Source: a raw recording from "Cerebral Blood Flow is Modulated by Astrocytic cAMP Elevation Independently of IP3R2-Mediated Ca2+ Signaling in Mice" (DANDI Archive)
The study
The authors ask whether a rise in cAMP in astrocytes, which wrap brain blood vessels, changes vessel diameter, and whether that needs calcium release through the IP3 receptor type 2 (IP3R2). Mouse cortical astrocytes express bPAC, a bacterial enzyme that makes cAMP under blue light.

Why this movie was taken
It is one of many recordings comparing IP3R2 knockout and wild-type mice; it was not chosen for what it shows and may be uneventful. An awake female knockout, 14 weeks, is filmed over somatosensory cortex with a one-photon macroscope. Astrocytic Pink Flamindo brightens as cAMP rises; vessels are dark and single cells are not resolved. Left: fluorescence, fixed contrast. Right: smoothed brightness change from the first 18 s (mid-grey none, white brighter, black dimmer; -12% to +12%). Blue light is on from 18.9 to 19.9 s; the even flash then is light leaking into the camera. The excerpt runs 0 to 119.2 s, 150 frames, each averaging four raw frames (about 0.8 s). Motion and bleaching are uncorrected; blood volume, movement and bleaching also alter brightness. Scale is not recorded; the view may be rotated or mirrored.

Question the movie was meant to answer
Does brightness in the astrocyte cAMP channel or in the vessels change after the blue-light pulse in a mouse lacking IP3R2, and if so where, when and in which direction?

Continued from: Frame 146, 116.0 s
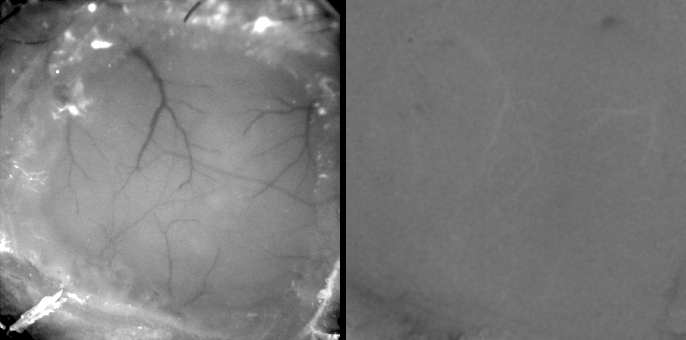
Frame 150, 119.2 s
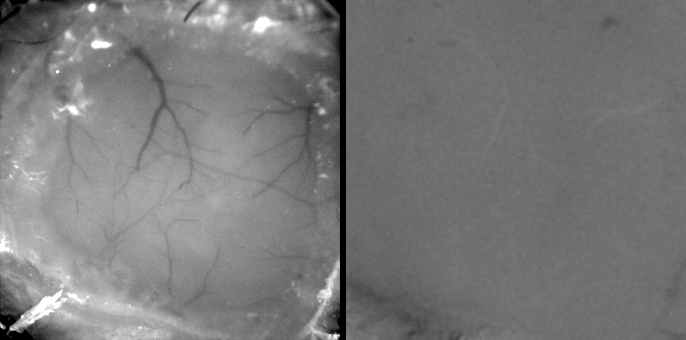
The cortex ends the recording near rest, with no regional astrocytic cAMP signal and only a small shift in blood content. The fork's trunk loses most of its faint pallor by 117.6 s, while one daughter and one branch of the opposite tree stay slightly pale. The parenchyma dims a little by 118.4–119.2 s, as expected with slight refilling, though these shifts barely exceed the noise. Bleaching is not reversible over seconds, so it cannot by itself explain pallor that comes and goes in the trunk, but it may still underlie the part that remains and the tissue lying below baseline.

Across this recording, the cAMP channel in the centre rose after the pulse, levelled off within about 5 s, held until about 41 s, fell to half by 60 s and was gone by about 95–100 s, without IP3R2. The vessels showed no clear sustained dilation or constriction alongside it. The branch's darkening just after the light was the deepest up to then and may be a response, but weaker swings occurred before the pulse and after the signal had gone, and equally deep ones came at 33.6 and 44.0 s, so one trial cannot assign it to cAMP.

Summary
Astrocytes here report cAMP with Pink Flamindo, while haemoglobin in nearby vessels dims the light. bPAC makes cAMP under blue light, and phosphodiesterases remove it. Before the pulse, vessels and tissue already dimmed and paled over seconds (dips near 4.8, 12 and 14.4–15.2 s), probably through changing vessel tone; the brain shifted by no more than about 2% of the fork trunk's width, too little to cause this. After the flash, the central and lower cortex stayed brighter at 20.8 s. Its excess over the surroundings reached a plateau near 6% by about 24–25 s and held to about 41 s; the brighter moment at 30.4 s was low blood volume. The excess then fell to half by about 60 s, a third by 67 s and an eighth by 82.4 s, and was gone by about 95–100 s, as expected if bPAC relaxed and phosphodiesterases cleared cAMP. The slender oblique branch darkened at 20.8 s, probably an arteriole dilating, and faded by 23.2 s. It darkened again repeatedly, as strongly at 33.6 and 43.2–44.0 s, and weakly at 104.8 s after the glow had gone. Tissue ended about 2% below baseline, probably from bleaching.

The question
Partly answered. The cAMP channel clearly rises after the pulse without IP3R2, mainly in central and lower cortex. It is separable from leaked light at 20.8 s, steady from about 24 to 41 s, still stands out at 67.2 s, and is absent at 119.2 s. Two wild-type recordings show a similar rise, plateau and decline, halving at about 63–68 s. Vessels do change: the slender branch darkens at 20.8 s and the fork at 21.6–22.4 s, suggesting brief dilation and filling, but no clear dilation is sustained. Vessels stay slightly darker than the tissue on average during the glow, by similar amounts in branch and fork, as sensor-free vessels in brighter tissue should. The branch's early darkening is almost twice as deep as its swing at 12.0 s, part of it from that effect, but equally deep events come 14 and 24 s later. In a second recording of this mouse the branch does not darken at 20.8–21.6 s. The vascular change therefore cannot be assigned to cAMP. Without controls lacking bPAC and matched averages across genotypes, what IP3R2 contributes stays open.

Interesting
1. A small focus, near the end of the slender branch's arm, brightens more than its surroundings and remains the most distinct part of the fading glow. It also brightens in the second recording of this mouse. Astrocytes there may express more bPAC or sensor, or clear cAMP more slowly. Its presence is certain, its cause is not. Two-photon imaging and histology would resolve the cells and expression.

2. The cAMP channel holds steady for nearly 20 s after a one-second pulse, then halves roughly every 11 s late in the decline. bPAC activity fades with a time constant near 10 s in other cells (PMC8522238), so slow breakdown or a sensor near saturation may help to hold the plateau. I am confident of the time course, less so of the mechanism. Varying pulse length and blocking phosphodiesterases, with a cAMP-insensitive sensor correcting for blood and bleaching, would separate them.

3. The slender branch leads the fork and the tissue by about 0.8 s, before the pulse and after it, and again in the second recording, although single swings can differ (33.6 s). This is good evidence for an arteriole filling tissue and then veins. The long crossing vessel darkens about 2 s after the branch here; it may fill late or belong to another territory, and my confidence in it is low. Movement and focus do not explain these opposite changes, but fast pulsation is undersampled. Faster two-photon diameter and flow measurements with pupil and locomotion tracking would test this.

